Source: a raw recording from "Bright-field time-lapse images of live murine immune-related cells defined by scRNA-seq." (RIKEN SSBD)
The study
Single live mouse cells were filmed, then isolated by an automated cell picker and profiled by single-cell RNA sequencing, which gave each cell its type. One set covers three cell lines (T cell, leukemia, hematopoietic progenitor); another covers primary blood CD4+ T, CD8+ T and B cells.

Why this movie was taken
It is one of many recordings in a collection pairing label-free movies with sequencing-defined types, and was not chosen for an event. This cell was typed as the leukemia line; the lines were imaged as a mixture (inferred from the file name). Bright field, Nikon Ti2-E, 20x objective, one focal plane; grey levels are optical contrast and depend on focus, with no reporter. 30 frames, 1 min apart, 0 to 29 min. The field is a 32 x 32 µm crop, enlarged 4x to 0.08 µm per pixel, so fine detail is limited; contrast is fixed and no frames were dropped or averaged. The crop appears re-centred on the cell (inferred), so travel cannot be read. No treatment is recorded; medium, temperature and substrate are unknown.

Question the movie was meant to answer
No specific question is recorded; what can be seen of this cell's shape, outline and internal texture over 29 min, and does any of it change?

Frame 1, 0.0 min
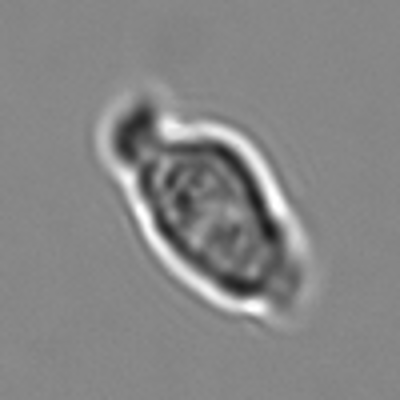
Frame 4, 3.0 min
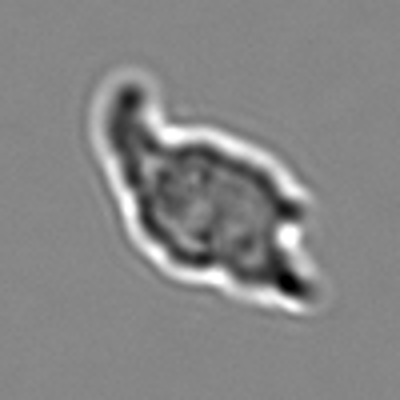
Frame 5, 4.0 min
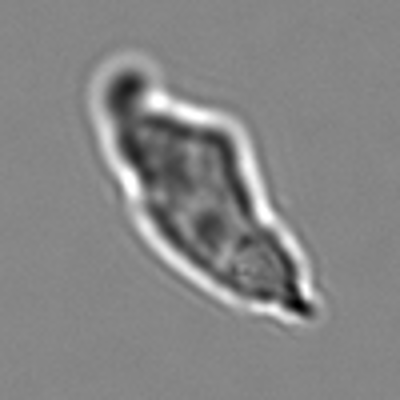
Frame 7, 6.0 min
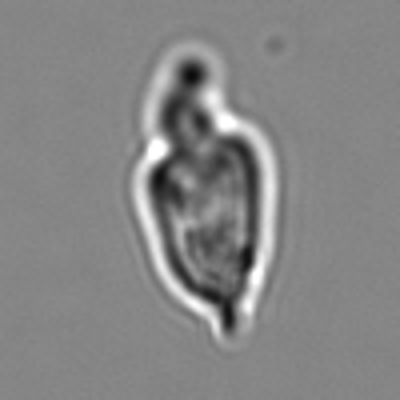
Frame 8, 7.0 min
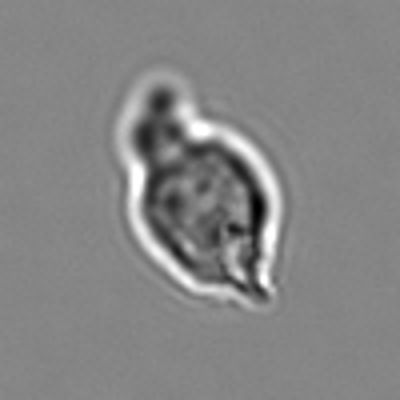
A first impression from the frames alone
The axis swings about 200 degrees away and back, ending near its starting heading. The frames show the tail pointing the same general way at 0-8 min and again at 23-29 min. Between these it sweeps round in one sense (about 11-18 min), pauses for a minute or two, and sweeps back along a similar arc (about 20-24 min). The notes record the reversal but not the return to the original heading. Random pivoting need not restore a heading. Possible causes are a lasting external cue, a neighbour outside the crop, or a twisted tether on the tail or underside that winds up and recoils. Chance is also plausible with one excursion in one cell, and re-centring hides the path. At one frame per minute, the direction of each step is inferred from the smaller angle.

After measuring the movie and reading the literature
Crawling leukemia cell swings round its still tail
In one movie, a fast-crawling leukemia cell turned right round, then its tail tip stayed almost still for nine minutes while its front swung back to near the first heading and the cell made little further headway; why the tail stayed still was not tested.

Two tests needed for a cause are missing. Tail stillness was measured in one cell only, and no adhesion marker exists. What follows describes that cell.

The first reader saw the tail-to-front axis swing about 200 degrees and return. This holds: the axis averages -56 deg at 0-8 min, reaches +144 at 18-19 min and averages -65 at 22-29 min. The outbound turn takes several minutes; the return covers 165 deg in two.

Re-centring seemed to hide travel, but faint fixed background can be matched between frames. Single-step matches mostly exceed nulls from other movies and flipped frames. The same method shows a mostly round cell staying put and a tailed one travelling about 65 um. Left-out frames return to the same places, within 1 px, from 5 min on; the first minutes are insecure and step 2-3 min is unresolved. The texture may belong to the sensor or the dish, so a stable stage is assumed.

In that frame the cell first crawls at about 8.5 um/min, SE then E, and turns NW at 16-18 min with its tail carried along. Travel during the largest rotations supports the sense inferred from one frame per minute. Bend does not show that the front leads.

The return differs. Over ten frames from 20 min the tail tip stays within 0.79 um rms while the body spreads 6.2 and the front 12.9 um; from 22 min these are 0.74, 2.5 and 5.3. At 20-22 min the front moves 32 um net, the tail 1.8. Afterwards the cell makes little headway. The crop is not locked to the tail, which wanders 6.8 um within it.

A uropod held to the substrate is the best guess, at about 55%. Slowing began before the tip was still, and a paused cell with a quiet rear would look alike. The tether idea is half right: a nearly fixed tail point exists in the return, but the tail travelled through most of the outward turn, so winding round one point does not fit. Passive recoil at 20-22 min remains possible.

Coming back to the first heading needs no memory, but is not shown to be chance: shuffles match it modulo 360 in 5-12% of cases, or 50% in long blocks; among large excursions a return within 20 deg has chance 2-15%, or 52% in long blocks. The windows were post hoc and the field is unseen.

No U-turn with return appeared in the one comparable cell. The record is silent. The nearest paper opened describes relatively static uropods with exploring fronts in T cells; retraction failure and U-turns are also in print. Ten searches found no pivot of this size. One focal plane and one-minute sampling hide height and fast steps; enlargement and cropping do not plausibly create a still tip. Next: seconds-rate adhesion imaging, and tail-tip tracking across the dataset.

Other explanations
Unattached pause with a quiet uropod: about 30%. For: T cells in collagen show this; slowing preceded the still tip. Against: a 90 deg step in one minute round a tip that barely moved.
Tether that winds and recoils: about 10%. For: a fixed tail point during a fast return; bend does not show that the front leads (r 0.17 with the next turn, 0.31 with the previous). Against: the tail travelled 53.5 um net at 9-16 min and 35.8 um of path at 16-20 min, so no single point was being wound round, though at 10-11 min it moved only about 1.9 um. Passive recoil within 20-22 min cannot be excluded at 1-min sampling.
Lasting cue or heading memory as a contributor to the final heading: about 20%. For: given an excursion of 180 deg or more, a return within 20 deg modulo 360 has chance 2% by step shuffle (0.6% unwrapped), or 5, 15 and 13% with middle-window blocks of 1, 2 and 3. Against: 52% with blocks of 5, post hoc windows, sustained E travel before the NW turn, no resumed travel after return. The field is unseen.
Swapped ends or a new tail between frames: about 5%; tip-to-body distance stays 7-10 um.
Crop or tracking artefact: about 3%.

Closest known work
Nearest: PMC9090490 (opened, passages). T cells in 3D collagen run and stop; some test routes with several extensions while the uropod is relatively static, and a turning motif is named. Same: still rear, exploring front, little headway. Left as new: the measured swing of about 165 deg round a still tip, in one cell of a leukemia line.
PMC3808352 (opened, passages): uropods of FLNa-null neutrophils fail to retract; with MLCK inhibition, as it cites, they stay anchored. Differs: genetic or drug cause, elongation rather than swinging.
PMC10553818 (opened, passages): HL-60 cells stimulated at the back make U-turns or depolarise. Differs: imposed cue, no still tail described.
PMC2276041 (opened, passages): review of amoeboid T-cell polarity, uropods and directional oscillations.
PMC7237209 (opened, passages): speed and persistence of T cells in vivo; background only.
PMC10431918, PMC13694715 (not opened; abstracts): uropod detachment in extravasation.
PMC4747767, PMC20209 (could not be opened): titles on directional memory and orientation reversal, seen as references in a check.

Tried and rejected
Automatic darkest-blob tail finding picked the front; replaced by hand-seeded tips.
Single-step registration gave false peaks at 2-3 and 16-17 min; the second was solved by longer lags and mosaics, the first is unresolved. A mosaic run crashed and was rerun; 0-4 min could not be placed.
Bend does not predict the next turn (r 0.17, previous 0.31), so 'front-led' turning, used in the first version, is withdrawn.
Travel fits the axis at the end of a step (mean cosine 0.84; best circular shift 0.71) better than at its start (0.71, beaten by a shift at 0.83).
At 22-29 min four of seven steps point more than 90 deg from the cell's SE heading or nearly so (-120, 177, 164, -164 deg), at 2-3 um/min, close to the registration jitter of the round cell (up to 1.9 um/min). Body position still shifted 7.6 um net.
Step-shuffle chance of excursion plus unwrapped return, 0.2%, ignores turn persistence; blocks of 3 and 5 raise it to 1.5% and 17%.
Not run, calls exhausted: tail-tip stillness in plate2_66 during its slow phase.

